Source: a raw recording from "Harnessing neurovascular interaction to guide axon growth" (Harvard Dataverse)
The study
The authors grow microvessels from human brain endothelial cells (hCMEC/D3) and GFP-labelled human brain vascular pericytes in collagen/hyaluronan gels inside microfluidic devices, for use in spinal cord injury work. This movie is from the barrier assay; no neurons or axons are described in it.

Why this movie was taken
It is one of many fields recorded, with or without thrombin, to measure microvessel permeability; it was not chosen for what it shows, and a field need not contain a lumen. Low-hyaluronan gel, cultured without flow, day 5. 4-kDa FITC-dextran with 10 U/mL thrombin is perfused through the gel, outside the vessels, at 1 µL/min (cells and dye inferred from the paper). Grey is 488 nm fluorescence: GFP and dextran share this channel, and endothelial cells are unlabelled. Dye-excluding cells or lumens would look dark. Single confocal plane, 61 frames, 60 s apart, 0 to 60 min; 0.82 µm/pixel (field about 630 µm). Time 0 is frame 1; perfusion onset is unrecorded. Smoothed, shrunk, fixed contrast, gamma 0.7; not registered, so gel or focus drift can move cells or take them out of the plane.

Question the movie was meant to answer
With thrombin present, how does fluorescence inside any microvessel lumen compare with that of the surrounding gel over time?

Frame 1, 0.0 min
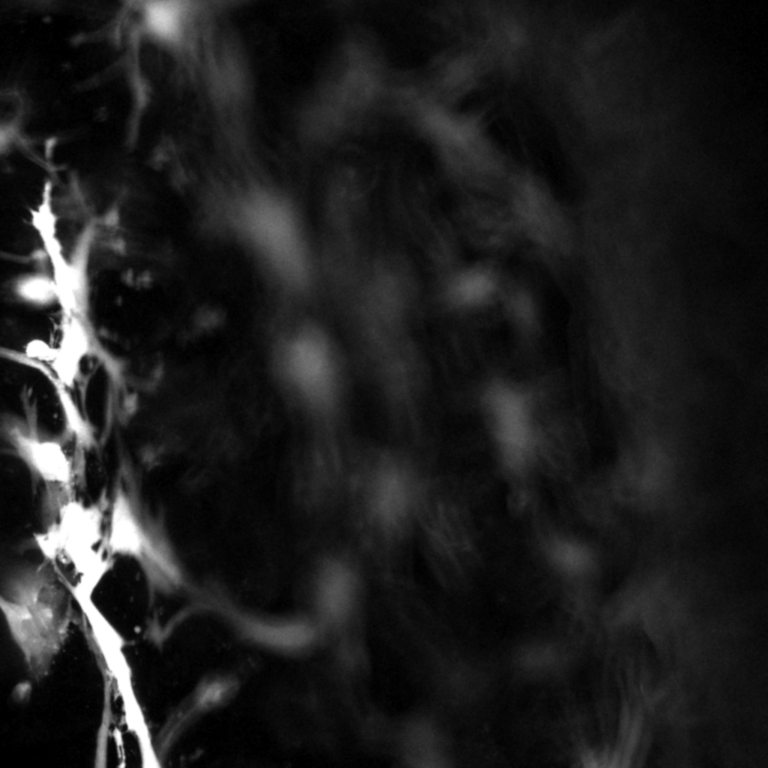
This gel culture rebuilds a brain microvessel from two cell types: hCMEC/D3 endothelial cells, which should line any lumen and seal it with tight and adherens junctions, and pericytes, which wrap and support that lining. Thrombin is known in other endothelia to cleave PAR1, raising calcium and activating RhoA, so that actomyosin pulls on the junctions and gaps open. Here 4-kDa dextran approaches from the gel side, so a sealed lumen should stay darker than the gel around it, while a leaky one should fill from outside inward.

At the start the GFP pericytes dominate the signal. Along one edge of the field they have joined into a dense, elongated cord, with bulky cell bodies, tapering processes and side branches reaching into the gel, one of them long and curved. Such end-to-end alignment would fit pericytes following an endothelial tube, but they could equally be linking to one another or following matrix fibres. The softer bodies elsewhere are probably pericytes above or below the focal plane.

The gel beside the cord is still nearly black, so little dextran has arrived there; the faint haze on the far side could be early dye or out-of-focus light. The dark spaces between processes therefore cannot yet be called lumens, and barrier function is still untested.

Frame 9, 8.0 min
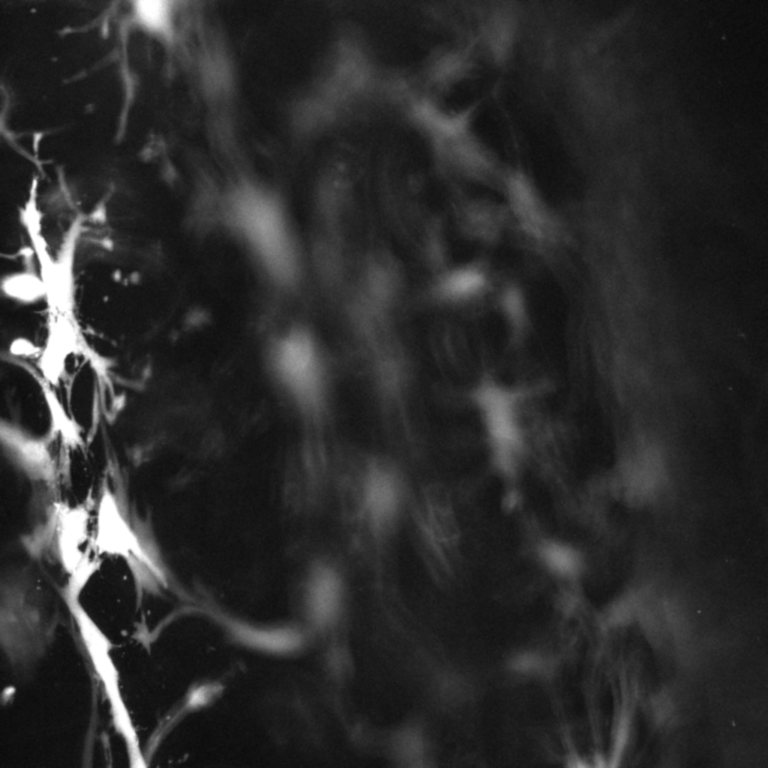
Dextran is probably starting to reach this part of the gel. The spaces between the cells have lifted from almost black to a faint, broad grey, mostly from about 5 min onward, with no sharp front. A 4-kDa dextran is small enough to move readily through the pores of a collagen/hyaluronan gel, so a gradual, widespread rise fits diffusion plus slow perfusion. The spaces framed by pericyte processes beside the cord remain dark, but so does some open gel nearby, so they do not yet show a barrier excluding dye.

The pericytes show no clear contraction to thrombin: the cord keeps its links and the long curved branch its shape. The cells shift sideways together by roughly 10 µm, and those at the two ends of the field also move about 8 µm farther apart along the cord's axis, a stretch of nearly 2%. Contraction would draw the cells inward, so the gel itself is probably swelling or being strained as perfusion begins. Some cells at the cord blur while a star-shaped pericyte deeper in the field sharpens its arms, which points to focus drift rather than new process growth. Endothelial junctions remain unseen, so any PAR1 response there is untested.

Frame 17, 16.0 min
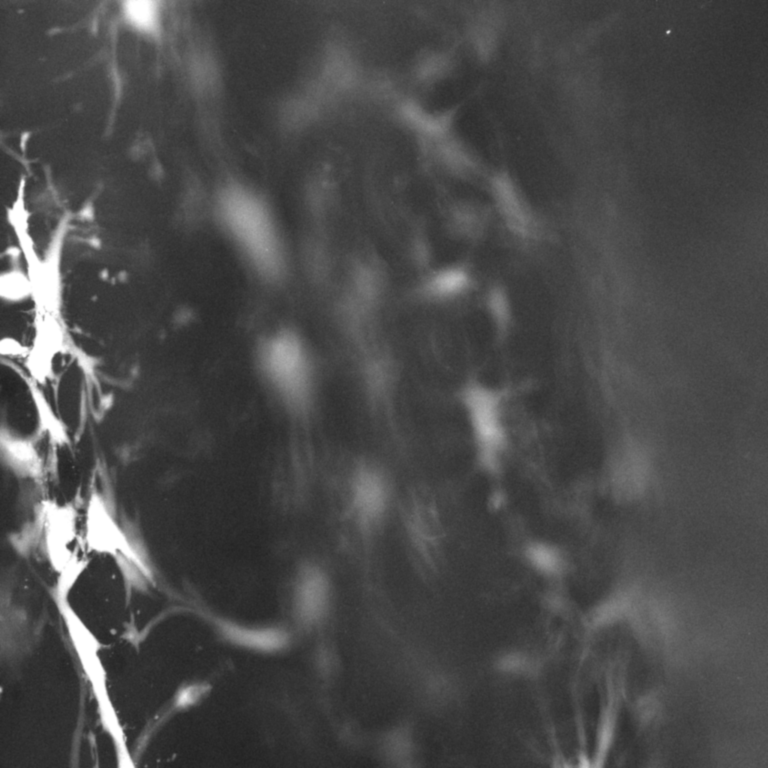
Dextran is now spreading through the gel in earnest, and most of it probably enters from the side opposite the pericyte cord. The open gel there, almost black at 8 min, brightens steadily and is now clearly brighter than the gel beside the cord, a gradient that fits diffusion with slow perfusion. Because that outer gel was still dark at 8 min, the far-side haze I first noted was more likely out-of-focus cells than early dye.

Some spaces enclosed by the cord's processes stay darker than the gel just beside them. They could be lumens behind an endothelial lining, or simply space filled by unlabelled cells that keep dextran out. Dye also reaches this side late, so a lag alone does not prove a barrier.

The pericytes keep their links and shapes, with no visible contraction. The whole network moves about 10 µm together, away from the brighter side, and the earlier stretch pauses, which fits gel or stage drift rather than migration.

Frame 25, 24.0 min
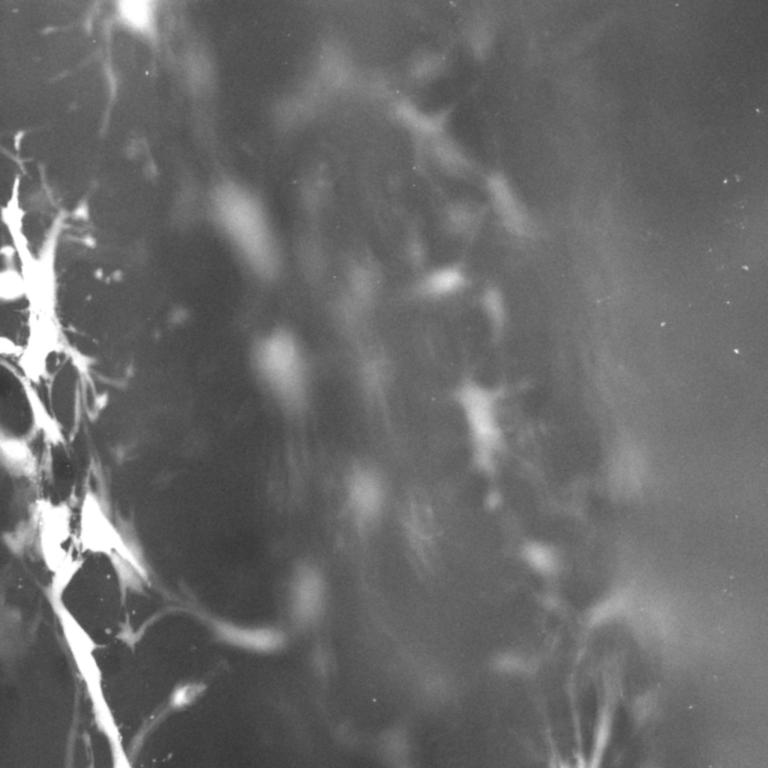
Dextran has now reached the gel right beside the pericyte cord, so the spaces inside the cord face their first useful test. The surrounding gel brightens steadily, and the far side stays brightest, as continued supply from there would predict. The spaces now behave differently. The narrow oval one is already as bright as the gel next to it, and the large angular one below the bulky cell bodies is within about 5–10% of it, so neither is clearly holding dextran out, although blur from the GFP processes around them may add a little light. A rounded space and a small irregular one below the oval stay darker, at about 85% and 75–80% of the nearby gel. Late arrival of dye on this side therefore explains their darkness less well than it did at 16 min.

In those two, something is probably keeping dextran out: either an endothelial lining around a lumen or unlabelled cell bodies filling the space.

The pericytes still show no contraction or retraction. Thrombin, about ten times dextran's mass, should diffuse more slowly, so its exposure here may have only begun. The network's shared drift has slowed to about 4 µm.

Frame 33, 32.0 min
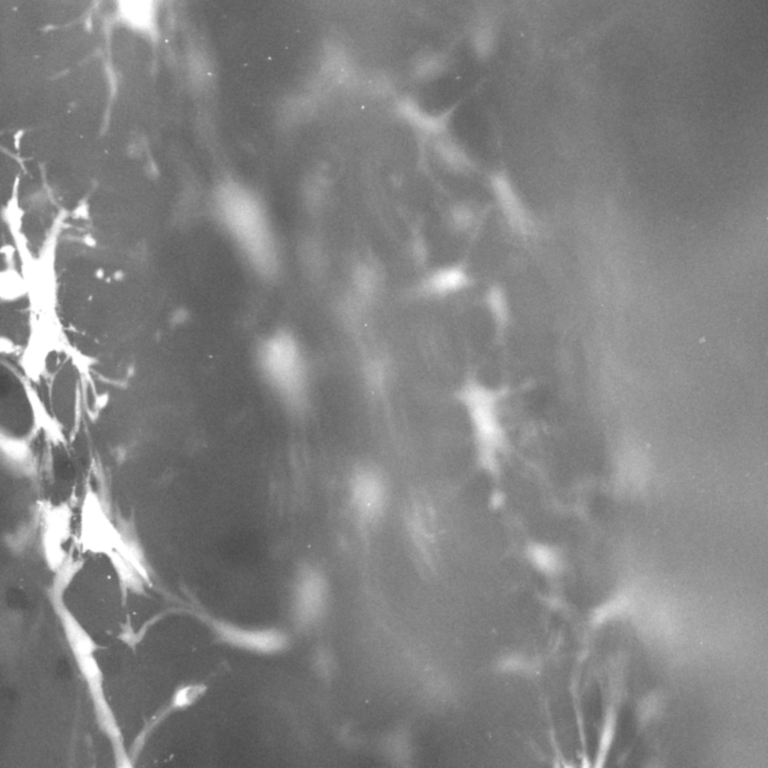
Dextran keeps building up in the gel at a steady pace, and the gel beyond the pericyte cord brightens in step with the gel beside it, so the cord as a whole is not a wall to it. This helps sort the spaces between the processes. The large angular space below the bulky cell bodies now matches the gel outside, as an open gel pocket would. The oval space also keeps pace with its surroundings, so it is a weak candidate for a sealed lumen, although a very leaky one could fill the same way. The rounded space and a small irregular one below the oval stay clearly darker, and their shortfall hardly changes, so they are not simply filling late.

Small round dark patches, roughly 15–20 µm across, now stand out near the lower cord against brighter gel. They are probably unlabelled cells, perhaps endothelial, that exclude dextran, so a dark space need not be a lumen.

The pericytes keep their shapes and links. The lower cord dims without retracting, which fits a small focus change. The cord is almost still while cells farther across move back by 2–3 µm, so the gel is again stretching slightly rather than being pulled in.

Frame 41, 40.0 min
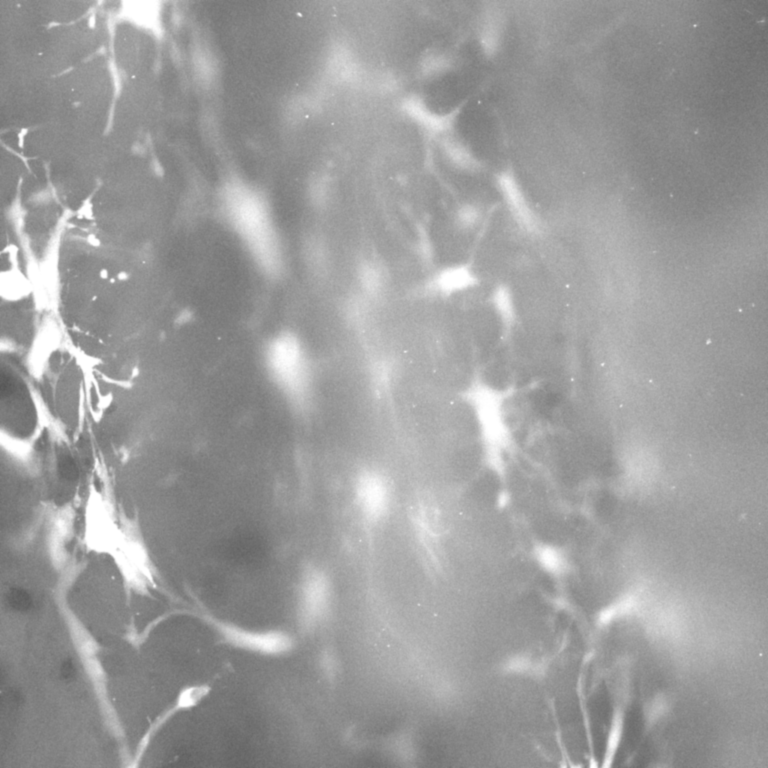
Dextran supply to the gel probably surges near the end of this interval. The field brightens at a steady pace until about 39 min, then roughly four times faster. Neighbouring fields of the same experiment speed up at the same minute but less strongly, so a shared cause such as delivery is likelier than anything these pericytes do. The broad zone between the central pericytes overtakes the far side and is now the brightest gel, so dye no longer grades simply from one edge. The gel beside the cord also narrows its gap to the far side.

The oval space still matches its surroundings: it is either open gel or a lumen too leaky to count as sealed. The rounded space and the irregular one below the oval stay about a quarter darker than nearby gel. The rounded space is darkest at one end. Dextran this small should mix across about 30 µm of open fluid within seconds, so an unlabelled cell occupying part of it, or overlapping blur, explains this better than a uniform lumen. The small round patches persist, and a soft-edged dark patch about 40 µm across lies in the gel near the curved branch, perhaps a cluster of dye-excluding cells off the plane.

Pericytes show no contraction. The network shifts about 3–5 µm toward the far side, and the lower cord dims further with its links kept, both fitting gel or focus drift. A thrombin effect on endothelium remains unproven.

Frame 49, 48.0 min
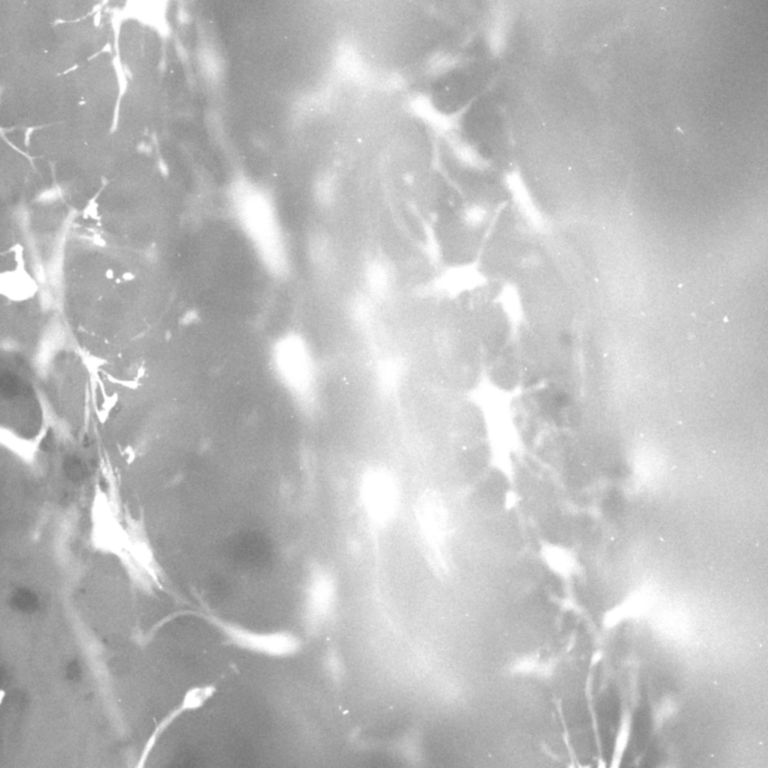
Dextran still loads the whole matrix, but the rapid rise that began just before 40 min eases after about 44 min. The far side and the zone between the central pericytes gain nearly twice as much as the gel beside the pericyte cord, so the difference across the gel widens again. The central zone stays brightest, either a preferred path for dye or gel with more out-of-focus GFP above and below it.

The oval space still matches its surroundings, so it shows no visible barrier. The rounded dark body inside the irregular space below it, about 20 µm across, is now more distinct and resembles the small patches by the lower cord, which favours an unlabelled, dye-excluding cell over a lumen. The rounded space stays darkest at one end while the rest approaches gel level, again fitting a cell in part of it.

The upper cord's pericyte processes fade without retracting, while several blurred pericytes across the gel brighten. With a shared shift of about 5–6 µm toward the far side, this fits a changing focal plane better than contraction or GFP loss. No clear lumen remains in which to judge thrombin's effect.

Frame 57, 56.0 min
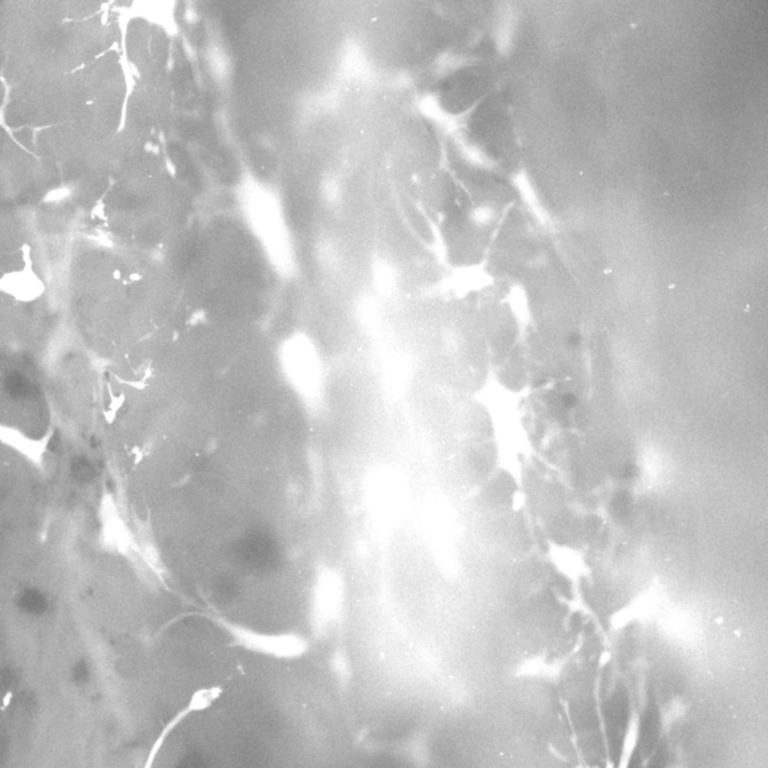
Dextran is now being redistributed rather than simply built up. Much of the outer gel dims by about 10% between 48 and 50 min and then holds, although its lower part hardly changes, while the broad zone between the central pericytes, already the brightest, gains another 12–14% until some blurred bodies merge into one glow. The gel beside the cord also keeps brightening. Global fading would not do both, and neighbouring fields keep rising, so the change is local. Supply or flow through this part of the gel may have shifted, but a changing focal plane that collects more out-of-focus GFP could contribute; this shared channel cannot separate them.

The glowing zone has no visible lining, so it cannot be called a dye-filled lumen. Round dark bodies beside the cord and near the star-shaped pericyte persist, some more distinctly, supporting unlabelled cells that exclude dextran.

The cord's processes fade further, but the pericytes in focus keep their shapes through another shared shift of about 6 µm toward the far side. That fits continued drift rather than contraction, and thrombin's effect on a barrier remains untested.

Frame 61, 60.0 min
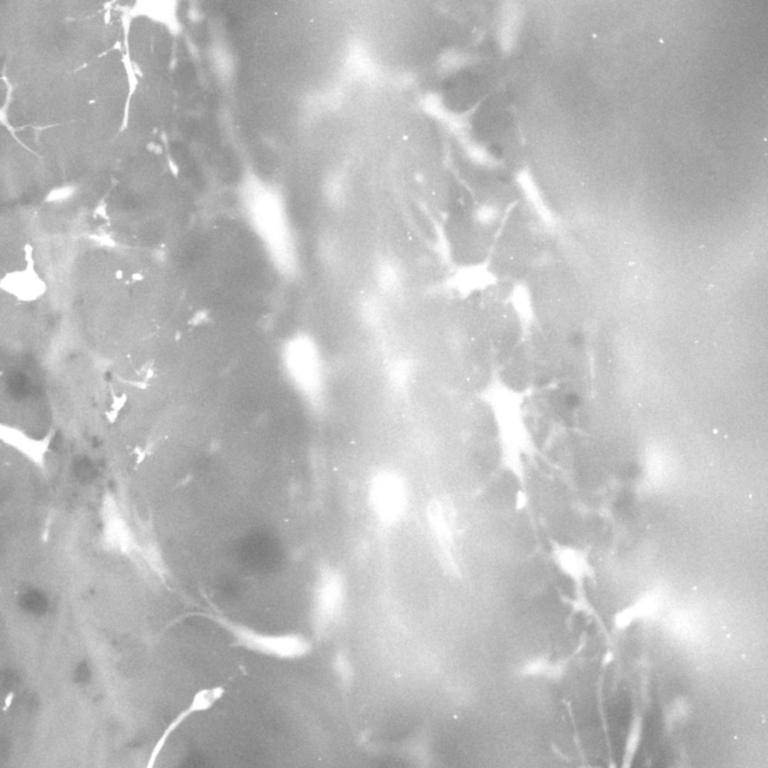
The dye pattern of the previous minutes now partly reverses. The bright zone between the central pericytes loses about 12–16% of its signal, mostly after 58 min, so a rounded and a slender pericyte that had merged into it stand apart again, while the middle of the outer gel brightens by about 11%. The lower outer gel dips and then begins to recover. GFP held inside cells should not trade places with signal in open gel, and the neighbouring star-shaped pericyte stays about equally sharp, so a passing pool of dextran now partly explains the 56 min glow better than out-of-focus GFP alone. Dextran this small could spread over 100 µm of open gel within a few minutes if local supply fell. A focus shift still contributes if the slender cell's clearer edges are not just due to less haze.

The pericytes still in focus keep their shapes and links, and the round dye-excluding bodies persist, so neither contraction nor dye entry into these probable cells is evident. This field ends without a clearly lined lumen to compare with the gel; it cannot show whether thrombin opened the endothelial barrier.

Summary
This gel holds GFP pericytes, which support vessels, and presumably unlabelled endothelial cells, whose junctions would seal any lumen. Dextran supplied through the gel tests that seal from outside: a tight lumen should stay darker than the matrix.

At 0 min a dense pericyte cord stands in nearly dye-free gel. A broad, faint rise by 8 min becomes, by 16 min, a gradient brightest opposite the cord, fitting diffusion plus slow perfusion. By 24–32 min dextran surrounds the cord; an oval and an angular space between its processes match or nearly match the gel, while a rounded and an irregular one stay darker and later show rounded dark bodies, probably dye-excluding cells. Near 39–41 min dye signal surges, also in neighbouring fields, and the central zone becomes the brightest gel. It glows most at 56 min and fades by 60 as part of the outer gel rebrightens, perhaps a local supply change plus focus drift.

The cord largely disappears by 60 min, while other processes sharpen beside it, so the plane has probably moved. The cells also spread apart by roughly 2–4%, as in two neighbouring fields, probably because the gel swells or strains. Pericytes still in focus show no clear thrombin contraction.

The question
The movie does not answer it. No endothelial lining or continuous lumen is identifiable, so lumen and gel cannot be compared. The best candidates were two spaces within the pericyte cord: the rounded one held about 85% and the irregular one about 75–80% of nearby gel signal at 24–32 min, but both later looked partly occupied by dye-excluding cells. The oval space matched its surroundings from about 24 min, which fits open gel or a very leaky lumen equally well. Focus changes between 32 and 60 min mean these spaces were not followed in one plane. GFP shares the dextran channel, and this field has no untreated comparison, so no thrombin effect can be inferred.

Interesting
1. Round bodies, mostly 15–25 µm across, stay dark at 48 and 60 min beside the cord and near the star-shaped pericyte; a softer patch about 40 µm wide lies near the curved branch. They are probably intact unlabelled endothelial cells, single or clustered. Neighbouring fields hold many such bodies, a few joined into dark strands. I am fairly confident they exclude dye, but unsure of their identity. CD31 and nuclear staining with a z-stack would test this.

2. Across the gel, pericytes form two more chains roughly parallel to the cord, about 150–200 µm apart and clearest at 48–60 min, and the late glow lies between them. They may follow shared endothelial tracks, aligned collagen or the edges of looser gel that carries dye. The alignment is moderately clear; its cause is a guess. Collagen reflection imaging plus CD31, and pericyte-only gels, would separate these.

3. A cluster of small GFP-bright globules, up to about 7 µm, persists beside the cord from 0 to 60 min, blurred at first and sharp by 8 min. They could be pericyte fragments from dying cells, or process tips crossing the plane. Confidence is low. A z-stack with annexin V and a membrane dye, before and after thrombin, would distinguish these; their presence before dye arrives argues against a thrombin effect.

